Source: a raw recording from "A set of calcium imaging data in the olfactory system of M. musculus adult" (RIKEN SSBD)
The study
In vivo two-photon GCaMP imaging of the adult mouse olfactory system (sensory neuron cell bodies, their axon terminals in glomeruli, and mitral/tufted cells), comparing activity during nasal airflow and during odors at several dilutions.

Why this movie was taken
It is one trial of a concentration series that also includes other dilutions, benzaldehyde mixtures and blanks. It was not chosen for what it shows and may be uneventful. The mouse is living and tracheotomized, with artificial sniffing at one cycle per 0.6 s (inferred). GCaMP3 reports calcium in mitral/tufted cells (dendrites in glomeruli, inferred). Odor: mixture containing valeraldehyde, 1:100 (inferred from the file label; proportions unknown). Stimulus times are not recorded; onset at about 55 s is inferred from sampled trials of the series, and the odor's end is unknown. Both panels show the same 509 x 24 µm strip. Top: fluorescence, lightly smoothed. Bottom: dF/F against the mean of 48-53 s, blurred 4 µm: black no change, red +30%, yellow +80%, white +150% or more, blue -25%, cyan -50%. 207 frames, 0.106 s apart, each the mean of 3 scans, cover 48.0-69.8 s of a 73 s recording. There is no motion or bleaching correction, and detector offset is not subtracted, so brightness shifts can be artifacts.

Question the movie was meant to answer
Does calcium signal along this strip change around the odor presentation, and if so where, when and in which direction?

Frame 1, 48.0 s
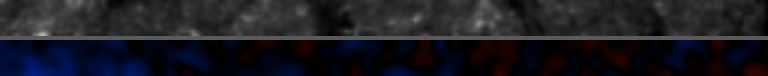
Mitral and tufted cells, the output neurons of the olfactory bulb, probably fill this strip with their apical dendritic tufts. Each tuft belongs to one glomerulus, where axons of sensory neurons expressing the same odorant receptor release glutamate onto it. GCaMP3-bright, finely mottled territories fit such neuropil, and the dark gaps between them are probably glomerular borders or blood vessels, which lack the sensor. Excitation opens calcium channels and glutamate receptors in the tuft, so GCaMP3 brightens; periglomerular and other local interneurons can hold firing down, so a tuft can also dim. Known work shows that airflow alone can drive sensory neurons, at least partly through mechanosensation (PMC7378796), so these cells may be rhythmically active before any odor. The valeraldehyde mixture, expected near 55 s, tests which glomeruli are recruited above that ongoing activity or suppressed below it.

The tissue is now in its pre-odor state. Most territories lie within a few percent of their own 48-53 s average. Only the territory at one end is more coherently low, by about 5-7%, so its tufts may be in a trough of ongoing, perhaps sniff-linked, activity; a single moment cannot tell this from slight tissue movement.

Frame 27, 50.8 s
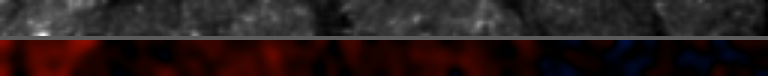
The tufts in the end territory follow a steady rhythm before any odor is expected, so their calcium is probably driven by airflow. GCaMP3 there peaks at 48.3, 48.95, 49.5, 50.1 and 50.75 s, once every 0.6 s, swinging about 8-10% to either side of its average. That is the inferred sniff cycle, and the earlier low state was one trough of it rather than lasting suppression. In other work the output neurons also lock to sniffing without odor (PMC7378796).

Most neighboring territories carry the same rhythm more weakly, by about 3-5%, and peak at slightly different times. The far-end tufts lead by about 0.1 s, the inner part of the end territory falls in between, and the central territory peaks with the end one. The tissue shifts sideways by less than about 0.3 µm, too little to produce the swings, and the different phases fit separate glomerular inputs better than one focal movement, although a small axial component is not excluded. Recovery within one sniff means GCaMP3 can follow this rhythm, if blunted. Any odor response must exceed it.

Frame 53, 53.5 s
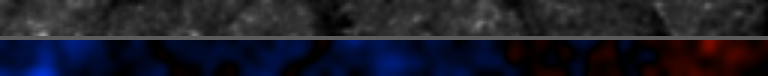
The mitral and tufted tufts are still in their pre-odor regime, and the end territory keeps pulsing once per sniff. It peaks at 51.3-51.4, 51.9, 52.5 and 53.1 s and falls about 8% below its average at 53.5 s, the next trough. Neither the size nor the timing of the pulses has changed since the start, so the drive, probably airflow on sensory neurons, is stable.

The dimming at 53.5 s spans most of the strip because several glomeruli are near their own sniff troughs. The far-end tufts are already rising then, because they peak about 0.1 s earlier in each cycle. A phase order that repeats on every sniff, with almost no sideways shift of the tissue, makes movement a weak explanation for most of this modulation, though a small axial part cannot be ruled out. Because the dimming recurs each cycle, it is not evidence of odor-evoked inhibition.

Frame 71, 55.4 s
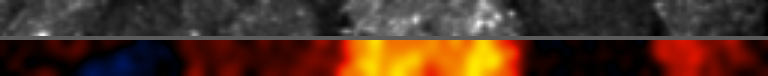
The mixture has probably reached the nose, and the mitral and tufted tufts of one central glomerulus are now strongly excited. GCaMP3 is at baseline at 55.2 s, about 25-28% above it at 55.3 s and just over 60% above it at 55.4 s across this territory, well beyond the sniff swings of 4-6% that it showed until then. The same mottled tuft structures brighten in place, and the rise stops at the dark borders, so tissue movement is a poor explanation. Sensory axons carrying one suitable receptor probably release glutamate onto all these tufts together, helped by dendrite-to-dendrite excitation within the glomerulus.

The territory just beyond stays near baseline, arguing for receptor-specific input. The far-end tufts begin to rise in the same frames but more weakly, to about 20%, which already exceeds their sniff peaks, and the territory on the other side of the responder has just begun, at about 9%. The end territory kept its 0.6 s rhythm up to 55.0 s, so airflow was steady and the new excitation is probably odor. No clear inhibition accompanies the onset.

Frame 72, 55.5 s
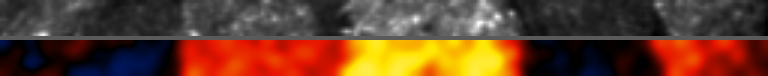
A second glomerulus is now joining the response: the tufts bordering the first responder went from barely above baseline to roughly a third above it within one frame, about 0.1 s. They brighten across the whole territory and the rise stops sharply where the end territory begins, so a shared burst of sensory input is likelier than tissue movement. Meanwhile the first glomerulus climbs more slowly, to just under 80%, as its tufts keep filling with calcium.

The second glomerulus reaches a 25-30% rise about 0.2 s after the first. Its sensory neurons may be reached later by odor or have a receptor that needs more of it, and early local inhibition could also delay its tufts; one onset cannot separate these. Far-end tufts rise further, to about 30%, well above their sniff peaks, which makes an odor contribution there likely. The intervening territory stays at baseline. The inner part of the end territory remains about 5% low just when its next sniff peak was due, a first hint that its airflow-driven activity is being held down or losing its input, although one missed peak is not yet proof.

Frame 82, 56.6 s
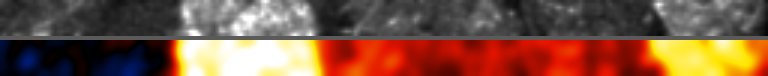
The glomeruli now diverge: the first responder's tufts are losing their calcium while the second glomerulus takes over. In the first, GCaMP3 peaks about 100-108% above baseline at 55.8 s, then falls to 20-30% by 56.6 s, with a time constant of about half a second. The second passes 100% by 55.9 s and reaches roughly 140%, and the far-end tufts rise to about 90%, making an odor response there convincing. The same tufts change brightness in place and neighbors move in opposite directions, so neither movement nor a simple end of odor explains this.

The first glomerulus probably loses most of its drive after about one sniff. Strong odor can make glutamate input itself adapt within a few inhalations (PMC8059884), so sensory adaptation is as good a candidate as GABA from periglomerular cells. Its signal is still above baseline, so net suppression is not shown.

The intervening territory is a late recruit that climbs by sniffs, to about 9% at 56.0-56.2 s and 24% at 56.6 s. The end territory's outer tufts rise briefly to about 18% at 55.7-55.8 s, nearly twice their usual sniff peak and later in the cycle, probably a weak transient odor response. Its inner tufts stay a few percent below baseline with no pulse on two sniffs, so their airflow-driven rhythm is suppressed.

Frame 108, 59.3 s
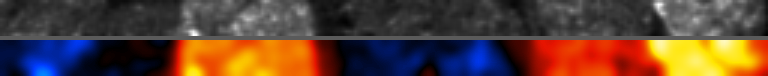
The mitral and tufted tufts settle into a glomerulus-specific mix of excitation and probable suppression, with sniffing still visible in the excited ones. In the first responder, GCaMP3 reaches baseline at 57.0-57.3 s and then stays flat at about 6% below it on the near side and 12% on the far side. Its sniff rhythm disappears too, which a small focal shift would not do. Its tufts have therefore probably lost even their airflow-driven input. Elsewhere, suppressed mitral/tufted calcium usually comes with reduced glutamate input (PMC8059884), so sensory adaptation or inhibition before the tufts is at least as likely as GABA acting on them.

The outer end territory stays below its average from 56.7 s and sinks to about 14%, with its rhythm halved. The inner end tufts, silent since onset, begin to pulse again from about 57.8 s, with peaks growing to 10% by 59.0 s.

The second glomerulus pulses every 0.6 s on a slow decline, its peaks falling from 141 to 106% and its troughs to 57%. Far-end tufts hold near 100% until 58 s and then ease to about 90%. The intervening tufts do the reverse, their sniff peaks building from 25 to 36, 48, 54 and 61%, so repeated sniffs keep adding drive there.

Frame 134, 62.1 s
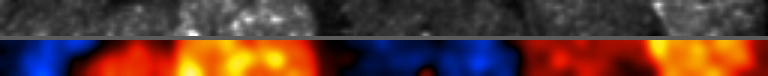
The odor probably ends within this interval, because several glomeruli change course together after about 61.3 s. The intervening tufts keep building until 60.8 s, when their sniff peaks reach 68%, then collapse to 17% by 61.9 s. The second glomerulus continues its sniff-pulsed decline, with peaks falling from 96% at 59.5 s to 75% at 61.3 s and its deepest trough, 34%, at 61.8 s. In weaker-odor trials of the same series strongly excited glomeruli lose their drive at about the same time, so an end of delivery some 6 s after onset is likelier than separate adaptation in each glomerulus.

The far-end tufts do not break at that moment; they drift down smoothly from about 85 to 60%, which fits slow adaptation or calcium and odor that clear slowly.

The inner part of the end territory pulses on every sniff, and its peaks grow from about 10% to 28% by 61.4 s. It pulses nearly in step with the second glomerulus, but it grows while that neighbor shrinks, so scattered light is a poor explanation. Its outer part stays 10-20% low, so the end territory probably contains two glomeruli. The first responder stays 6-13% below baseline and flat, with no sniff pulse at all, which strengthens loss of drive over a slow focal shift.

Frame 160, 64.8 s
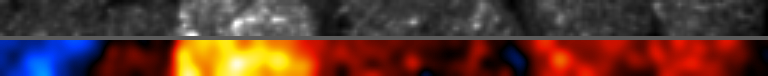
The bulb is now going through what looks like a post-odor rearrangement, in which two glomeruli that were losing signal come back. The second glomerulus jumps from a trough of 39% at 62.3 s to a sniff peak of 94% at 62.6 s and reaches 112% by 63.9 s. The first responder stays flat and low until 62.9 s, pulses at 63.1 s for the first time since its collapse, and climbs sniff by sniff to peaks of about 10-20% by 64.8 s. Odor left in the nose at a falling concentration could bring overdriven sensory neurons back into range, or inhibition recruited by strong odor could lift. Responses to odor removal are known in neurons around glomeruli (PMC3578271), but neither cause is reported here.

Far-end tufts fall from about 55% at 62.1 s to 17% at 63.5 s and then pulse between 17 and 28%, consistent with lost drive. The intervening tufts settle at 12-31% and now pulse opposite to the second glomerulus, although the two pulsed together during the odor. A changed sniff phase suggests a different source of input.

The inner end tufts pulse up to 30% on each sniff, while the outer ones sink to 20-24% below baseline. The tissue has shifted sideways by about 1 µm, so a focal contribution to the size of these changes is not excluded, but it cannot explain returning pulses or opposite phases.

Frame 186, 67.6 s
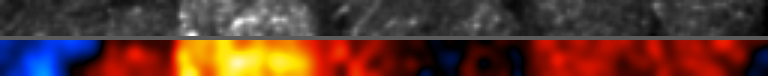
The mitral and tufted tufts have reached a fairly stable late state, in which nearly every glomerulus pulses once per sniff around its own level. The second glomerulus still swings between about 65 and 105%, but its sniff peaks decline slowly, from 108% at 65.0 s to 91% at 67.4 s. Because the odor probably ended several seconds ago, this is likely a lingering response, driven by odor still clearing from the nose or by persistent excitation, rather than continued delivery.

The first responder holds about 10-20% above baseline beside the second glomerulus and 0-14% farther away, and its sniff rhythm is fully back. Its pulses now come about 0.2 s earlier in the cycle than before the odor, so residual odor-driven input is more likely than a plain return of airflow drive. They also peak slightly before the neighbor's, which argues against scattered light. The uneven level may reflect different input within the territory or two glomeruli.

The inner end tufts keep pulsing between about 6 and 28% at the same point in the cycle as before the odor, as airflow drive would. The intervening tufts pulse between 11 and 29% opposite to the second glomerulus on every sniff. Movement could add to this, but the repeated opposite phase makes it a real difference in timing. The outer end tufts remain about 20% low.

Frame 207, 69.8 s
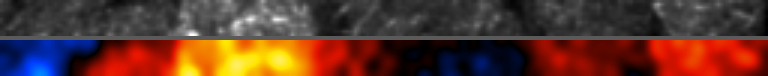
The mitral and tufted tufts end the sampled period in a slowly fading, sniff-pulsed late state. The second glomerulus still pulses every 0.6 s, but its peaks ease from about 88 to 79% and its troughs from 63 to 50%. The inner end tufts pulse with it at a lower level, between 8 and 28%, and the intervening tufts oppose both, between 11 and 28%. The regular cycle shows that airflow still shapes the input of each glomerulus, and the slow fall of the largest response fits residual odor or persistent excitation running down.

The first responder is fading as well: its near part falls from pulses of 20% to about 10%, and its far part slips to a few percent below baseline in the troughs from 68.1 s and through most of the last second. Its earlier comeback was therefore transient. Far-end tufts instead recover modestly, to peaks of 32-35%.

The end territory's outer tufts are still the most lastingly low, but they ease from about 19 to 10-15% below baseline, so their suppression is beginning to lift. A fall of this size with a weakened sniff rhythm suggests lost or inhibited airflow drive, although a small focal contribution is not excluded.

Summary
Mitral and tufted cells probably fill this strip with apical tufts, each tuft receiving glutamate from one receptor type's sensory axons while local interneurons restrain it. From 48 to 55 s, most territories pulsed once per 0.6 s sniff, by up to about 10% and with slightly different phases, probably from airflow. At 55.3 s a central glomerulus was excited, peaking at 100-108% above baseline at 55.8 s. Its neighbor followed about 0.2 s later and reached about 140%. Far-end tufts rose to about 100%, while the territory between them and the first responder was recruited sniff by sniff from 56.0 s, reaching 68% at 60.8 s.

The first responder fell below baseline from 57.5 to 63 s and lost its sniff rhythm. The end territory's inner tufts stopped pulsing at onset, then resumed and grew; its outer tufts stayed low from 56.7 s. From about 61.3 s the glomeruli changed course together: the intervening tufts collapsed, the far-end tufts followed after 62 s, the second glomerulus rebounded to 112%, and the first responder began pulsing again. This is probably the response to odor ending.

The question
Yes: calcium changes around the expected odor time, differently in each glomerulus. Excitation is clear: the first responder from 55.3 s, the second glomerulus and far-end tufts by 55.5 s, and the intervening tufts by 56.6 s. Decreases are smaller but well supported: the inner end tufts lose their pulse at 55.2-57.5 s, the first responder lies 6-12% low and flat at 57.5-63 s, and the outer end territory lies 10-24% low from 57 s. In the blank of the same series these territories kept their sniff rhythm and none fell lastingly by such amounts, so bleaching does not explain the decreases. The blank's largest brief rise was about 13%, at the far end. Sideways drift is negligible during the first responder's low period and reaches about 1 µm later, so a focal contribution to the size of late changes remains possible.

Onset and the coordinated change near 61.3 s recur at similar times in the other odor trials examined, which supports an odor pulse of about 6 s, although stimulus times were not recorded. The inner end territory's late rise of about 17% is only partly odor-related, since the blank rose by about 8%. The mixture's individual components cannot be separated.

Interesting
First, the first responder switches from excitation to flat suppression within two seconds, yet at 1:8100 the same territory kept pulsing at about 50-60% throughout the odor. The shutdown therefore seems to depend on concentration, in single trials. Strong odor elsewhere makes glutamate input adapt, and suppressed mitral/tufted calcium usually comes with reduced glutamate (PMC8059884), so sensory adaptation is a leading candidate; interglomerular inhibition can also make responses fall at high concentration (PMC11908152, preprint). I am confident of the switch but not of its cause. Imaging glutamate and sensory-axon calcium in this glomerulus, then blocking GABA receptors locally, would separate them.

Second, the second glomerulus rebounds after the probable odor end, and the first responder recovers with it. If odor clearing slowly passes back through a concentration the sensory neurons can follow, both would return, but release from inhibition fits too. Confidence is moderate. Recording odor concentration in the nose, and varying pulse length, would test this.

Third, glomeruli keep distinct sniff phases, and the intervening tufts change from pulsing with the second glomerulus to pulsing against it. I am confident of the rhythm and moderately confident of the change in phase. Recording airflow, then changing the sniff rate, would show whether phase follows airflow or odor.

